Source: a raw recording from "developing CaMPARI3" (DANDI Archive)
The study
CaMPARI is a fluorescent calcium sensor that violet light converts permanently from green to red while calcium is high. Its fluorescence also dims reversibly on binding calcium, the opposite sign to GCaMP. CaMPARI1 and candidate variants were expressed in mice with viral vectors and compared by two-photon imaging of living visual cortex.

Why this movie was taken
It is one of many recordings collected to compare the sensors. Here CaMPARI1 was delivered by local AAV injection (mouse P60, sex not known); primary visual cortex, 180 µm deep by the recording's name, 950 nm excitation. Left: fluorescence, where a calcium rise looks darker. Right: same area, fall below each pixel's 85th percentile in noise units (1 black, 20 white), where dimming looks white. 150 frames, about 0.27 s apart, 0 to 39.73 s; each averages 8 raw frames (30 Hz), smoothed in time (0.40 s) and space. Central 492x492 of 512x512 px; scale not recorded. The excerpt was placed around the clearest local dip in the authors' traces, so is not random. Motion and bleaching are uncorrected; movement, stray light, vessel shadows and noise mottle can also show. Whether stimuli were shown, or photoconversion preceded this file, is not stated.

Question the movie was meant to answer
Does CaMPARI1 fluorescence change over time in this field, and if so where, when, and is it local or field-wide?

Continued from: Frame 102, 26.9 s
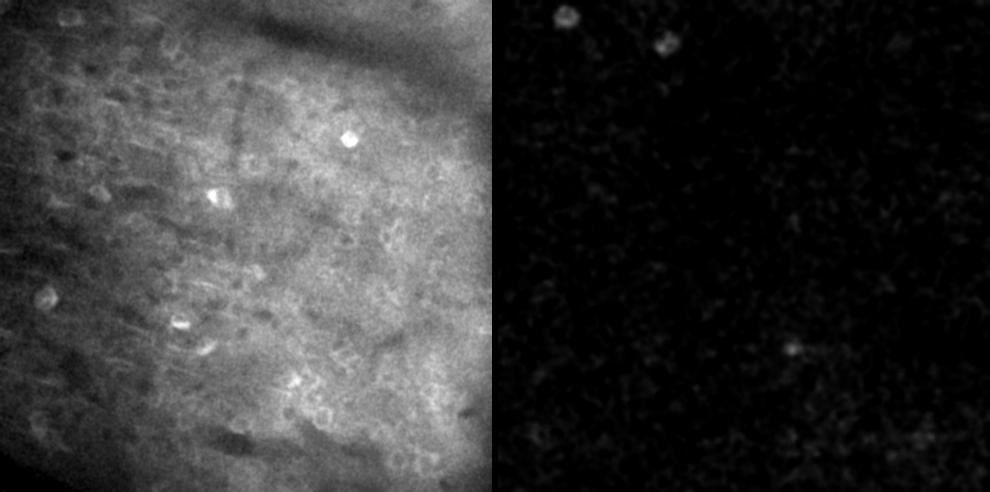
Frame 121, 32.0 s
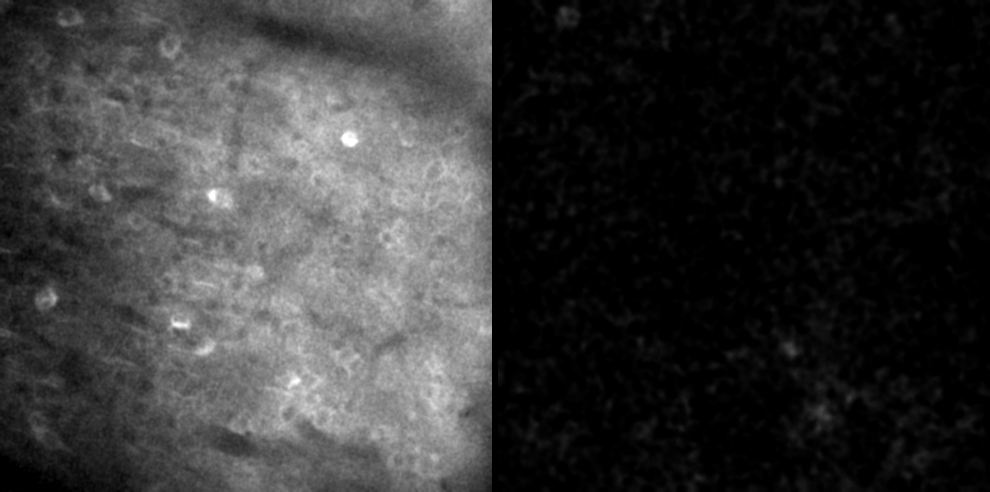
The two upper somata finish recovering, then weak dimming returns across the field, the third time it has done so at intervals of roughly 12 s. Their CaMPARI1 dimming is nearly gone by 30.4 s, when the tissue is at its quietest, as expected once pumps have restored low calcium. By 32.0 s the mottle has risen again and the top-edge soma shows a faint ring, while the second soma remains a clear, undimmed ring. So regular a recurrence suggests a timed drive, probably a repeated visual stimulus, because other recordings of this sensor dim on the same 12 s cycle. Slow brain displacement would have to keep that timing too.

The patch above the lower ring group persists through 28.5 s, weakens by 29.3 s and rebuilds at 32.0 s. It is joined by a diffuse patch in the place of the soma beside the lower ring group, which dimmed strongly in the first bout but not in the second. That patch starts to build at about 31 s, slightly before the field as a whole, so its first rise may be spontaneous activity or noise. The earlier patch, now showing recovery, stays only a weak calcium candidate.

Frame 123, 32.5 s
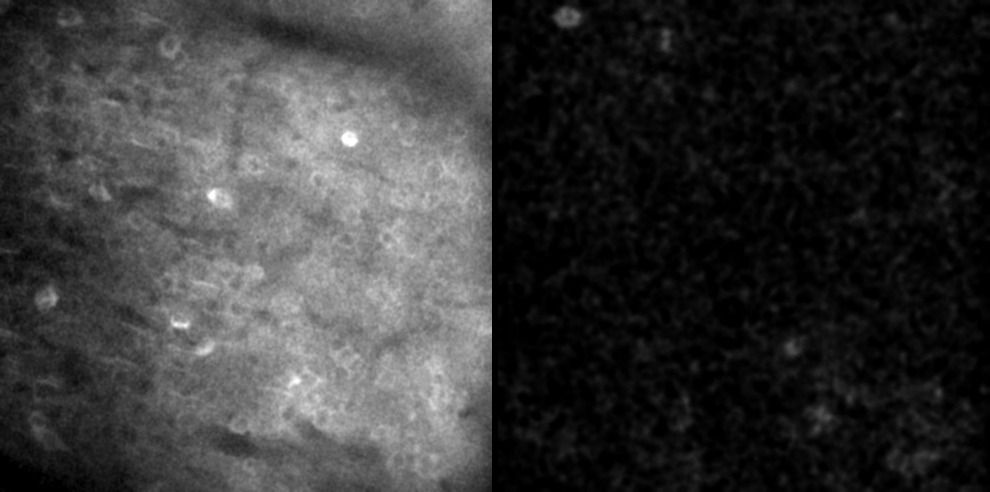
The top-edge soma is recruited again, and the second soma begins to follow, so the third field-wide episode repeats the start of the earlier two. Over about 0.5 s, the top-edge cell's CaMPARI1 dimming grows from a faint trace to a clear ring around its nucleus, while the second cell gains two weak spots on its outline. A recurring input probably drives the same neurons, with calcium entering the top-edge cell sooner or in larger amounts.

The background dimming also strengthens across nearly the whole field, from about 3% to 4.5%, so shared neuropil activity accompanies the two cells. The tissue stays in register, with nothing to show that it has been displaced. The 12 s spacing is what a repeated stimulus would give, although a stimulus is not recorded here.

The patch above the lower ring group and the one over the soma beside that group barely change relative to their surroundings, so they do not share the top-edge cell's rise.

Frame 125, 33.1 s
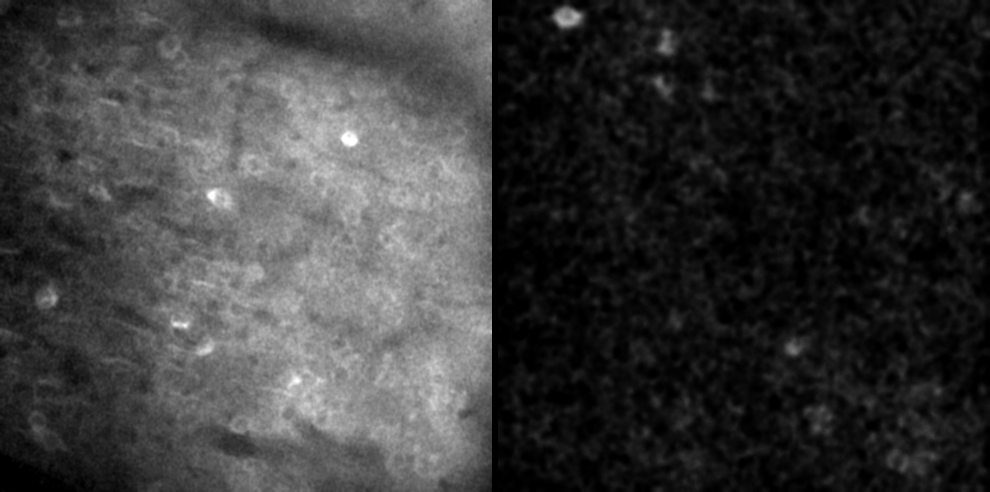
The third upper soma now joins the other two, so the trio is recruited for a third time, again led by the top-edge cell. That cell's CaMPARI1 dimming strengthens into a fuller ring around its nucleus, the second cell's two weak spots grow and begin to merge, and the third appears faintly at 32.8 s and is clearer by 33.1 s. A recurring shared input could explain this order if spikes load the top-edge cell with calcium soonest.

A soma at the brighter margin also begins to dim, which it did not do in the first two bouts, so each bout may recruit a partly different set of neurons. Neurons tuned to different stimulus directions would behave this way, although nothing here reports the stimulus.

The second soma's fluorescent ring fades but keeps its position, and the compact bright bodies barely move. Sideways motion is therefore a poor explanation, and a depth shift has no other sign in the surrounding anatomy.

Dimming also rises across most of the field to nearly 6%, as in earlier bouts. The patch above the lower ring group strengthens only slightly, and a faint spot beside the third soma is too weak to call.

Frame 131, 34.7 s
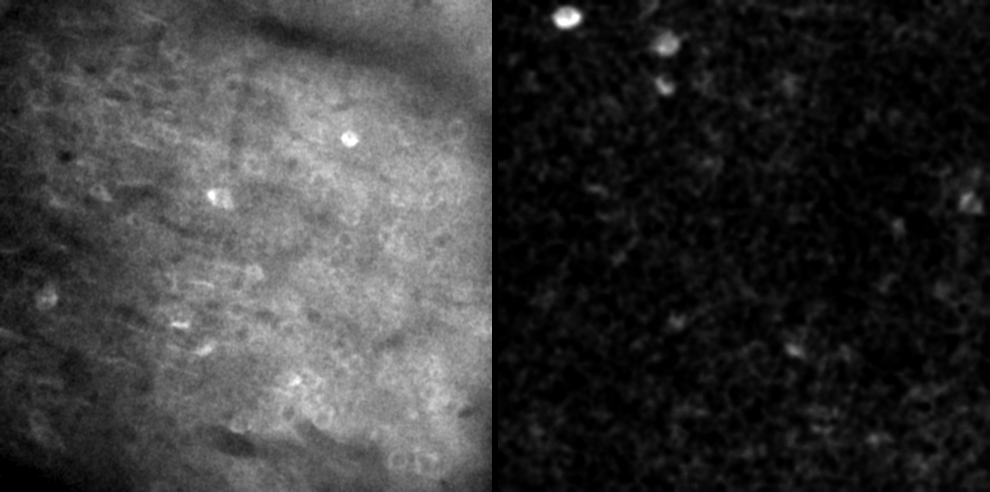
The three upper somata dim strongly as the field-wide component passes its peak, so calcium in these cells stays high while shared neuropil activity starts to subside. The field reaches about 6% below resting brightness at 33.6 s and is still about 5% down at 34.7 s. The top-edge cell's CaMPARI1 dimming closes over its nucleus by about 33.6 s and then holds. The second soma grows more slowly from two spots into a rounded patch, and the third brightens in the map as an uneven crescent. Repeated spiking could load these cells with calcium faster than pumps clear it.

The second soma's cytoplasmic ring nearly disappears into the neuropil, and a small ring beside it, already faintly visible earlier, is simply left exposed. Defocus could also erase a ring, but other rings do not gain clear contrast as these cells fade.

The soma at the brighter margin builds through 34.7 s and loses about twice as much fluorescence as the tissue around it. It is a good candidate for a neuron that responds only in this bout. The patch above the lower ring group persists nearly unchanged, while dimming over the soma beside that group weakens.

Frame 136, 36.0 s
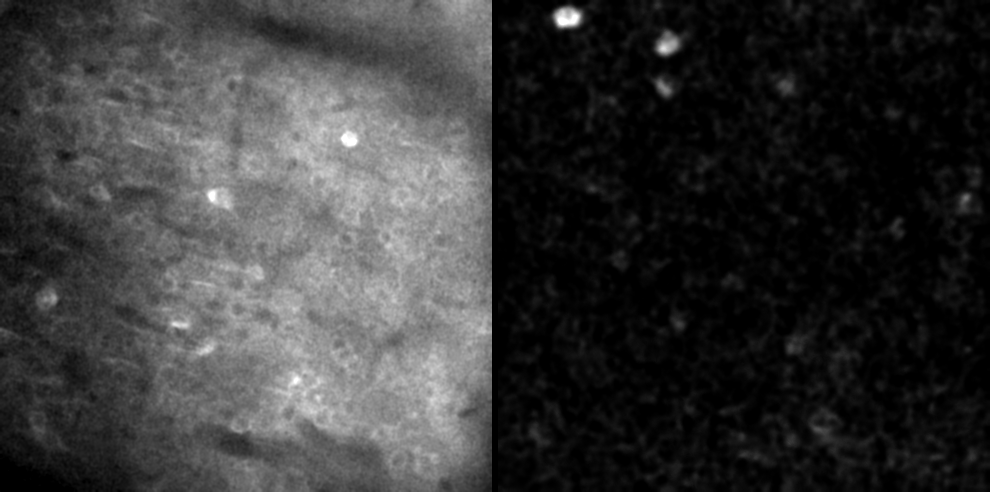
The three upper somata hold their dimming while the rest of the field slowly eases, so raised calcium again outlasts the shared component mainly in this trio. The second soma changes most: its CaMPARI1 dimming strengthens until about 35.7 s, from a diffuse patch into a brighter, uneven ring. Continued spiking could still be loading its cytoplasm. The top-edge cell has plateaued, with a darker nucleus reappearing by 36.0 s, and the third stays about as strong, suggesting that calcium entry and clearance are roughly balanced in both.

Another soma in the upper tissue, toward the brighter side, is also weakly dimmed and stands out most at about 36 s, although it barely responded before. The patches at the brighter margin and above the lower ring group weaken gradually from about 35.2 s, alongside the lower-field mottle, as calcium clearance would predict.

The faint ring of dimming near the lower ring cells lies at the same soma that dimmed strongly in the first bout. It has been weakly dimmed since the start of this bout and only looks clearer as the background fades. The trio's persistence in quieter tissue argues against a field-wide brightness loss.

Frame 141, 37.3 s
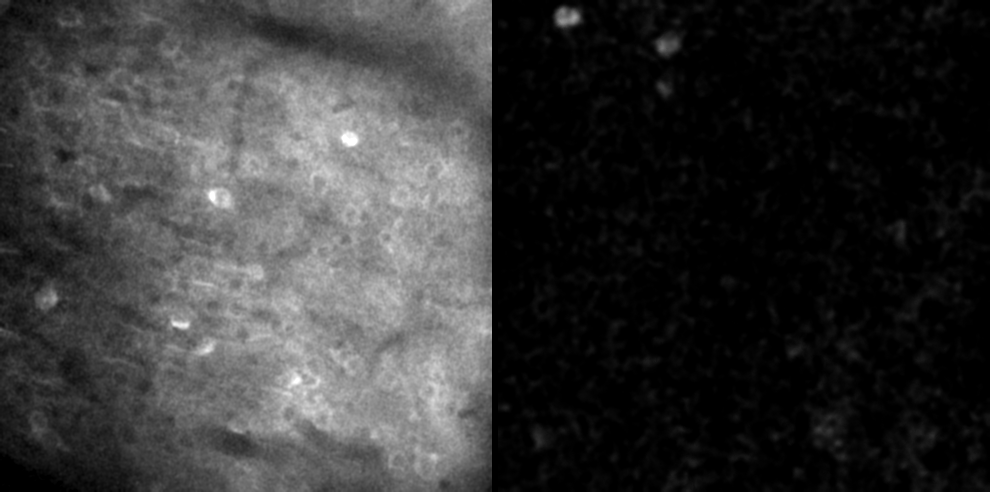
The three upper somata begin recovering together, the third time their dimming has given way as the whole field quiets. Each cell's CaMPARI1 dimming falls gradually from about 36.3 s. By 37.3 s the top-edge cell is a weaker ring around its nucleus, the second a dim patch and the third a faint smudge. Spiking has probably slowed and pumps now outpace calcium entry, with slow release by the sensor smoothing the decline.

The neuropil mottle fades over the same second, as do the patch at the brighter margin and the extra soma in the upper tissue. The second soma's own cytoplasmic ring re-emerges in its old place, and the bright streak brightens again without moving. Such shared timing fits the end of a common drive. Tissue returning to its reference depth would also brighten these cells together, but it should make others fade, and no cell does so clearly.

At the soma beside the lower ring group, the faint ring of dimming becomes diffuse but persists, so recovery is not uniform.

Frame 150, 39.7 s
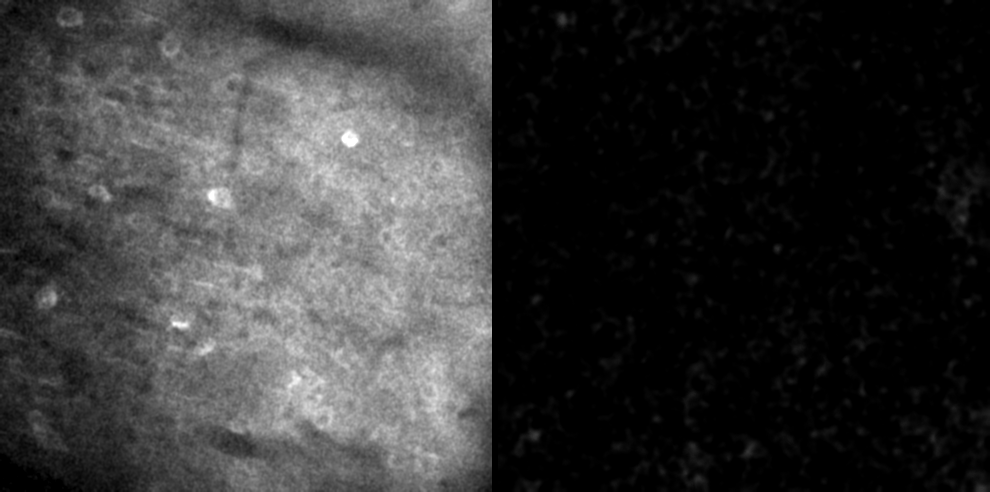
The three upper somata complete most of their third recovery, so their CaMPARI1 dimming is again largely reversible. The third cell fades first and is gone from the map by about 38.9 s. The second follows by 39.5 s, and the top-edge cell keeps a weak ring until only a trace remains at 39.7 s. Pumps restoring low calcium could produce this order, with the top-edge cell clearing the largest load last. Both larger cells are again clear cytoplasmic rings. The top-edge cell is still about a tenth dimmer than before its first bout, as it was between bouts, which could be slow release of calcium by the sensor, residual activity or some local loss of sensor fluorescence.

Dimming at the soma beside the lower ring group fades by 38.4 s. A diffuse patch at the brighter margin grows slightly, but the final frames are noisier, so it is not a convincing event.

The whole field ends within about 2% of its best brightness, which argues against strong bleaching. CaMPARI1 fluorescence therefore changes reversibly, both weakly field-wide and strongly in a few somata, in three bouts about 12 s apart. Recurrent firing, probably driven by a repeated stimulus, is now the better explanation; depth movement may contribute but has no clear sign of its own.

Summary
Neurons in superficial visual cortex carry CaMPARI1 in their cytoplasm, so somata appear as rings within labelled neuropil. Spikes admit calcium, which binds the sensor and dims it; pumps and buffers then lower calcium, and fluorescence recovers.

The tissue stayed near its bright baseline until about 6.9 s. Field-wide dimming then appeared by 8.5 s and reached about 5%, with much stronger dimming in scattered somata. One soma beside the lower ring-cell group dimmed from about 8.8 s and nearly recovered by 12.8 s, while the top-edge soma and the one below it stayed dim until about 15.7 s and were nearly recovered by 19.7 s. These two and a third upper soma dimmed again from about 20.3 s, recovering between 24 and 30 s, and once more from about 32 s, recovering mostly by 39.7 s.

Recurrent spiking probably drives these bouts. The tissue stayed in register to about a quarter of a pixel, most compact bright bodies kept their shape, and no cell brightened as others dimmed, so depth movement is a weaker explanation, though not excluded.

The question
CaMPARI1 fluorescence does change over time, both weakly across the field and strongly in a few cells. Field-wide dimming starts around 8, 20.5 and 32 s, peaks at about 5 to 6% near 12, 22.4 and 33.6 s, and eases over several seconds. Strong dimming is local, mainly in the three upper somata: the top-edge cell loses about 28 to 32% of its fluorescence, the second 22 to 26% and the third 14 to 18%. The lower soma loses nearly 19% in the first bout, does not stand out in the second and dims only weakly in the third. The near-empty map at 39.7 s shows reversal, although the top-edge cell stays about a tenth dimmer than at first.

The movie therefore answers where, when and how widely clearly. Calcium is the likeliest cause but is not proven, because nothing here reports calcium independently of brightness. The fall is roughly proportional to local brightness, so added or lost stray light does not explain it.

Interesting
1. The bouts start about 12 s apart, and in five other CaMPARI1 recordings, four of them from other mice, most field-wide dimming also starts near 8 to 9 s of a 12 s cycle counted from the start of recording. This suggests a timed visual stimulus. In other work with this sensor, gratings lasted 4 s and were followed by 4 or 8 s of grey (PMC9871923). Confidence in a timed drive is high, and moderate that it was visual, since no stimulus is recorded in this file. The stimulus log, or the same field viewed in darkness, would test this.

2. The field-wide dimming reaches half recovery before the top-edge and second somata in each bout, by roughly 1 to 4 s. Shared neuropil input might lead to more prolonged firing in a few cells, or the larger calcium load in those cells might take longer to leave a slow sensor (PMC6202339). Confidence is low to moderate. Axon-targeted and soma-targeted sensors, with depth correction, would separate these.

3. Different cells join different bouts: the lower soma responds strongly only in the first, a soma at the brighter margin only in the third, and the upper trio in all three. Neurons tuned to different stimulus directions would behave this way. Confidence is moderate that the cells differ and low that tuning is the reason. Many repeats of known directions, or a calcium-blind CaMPARI mutant as a control, could decide.

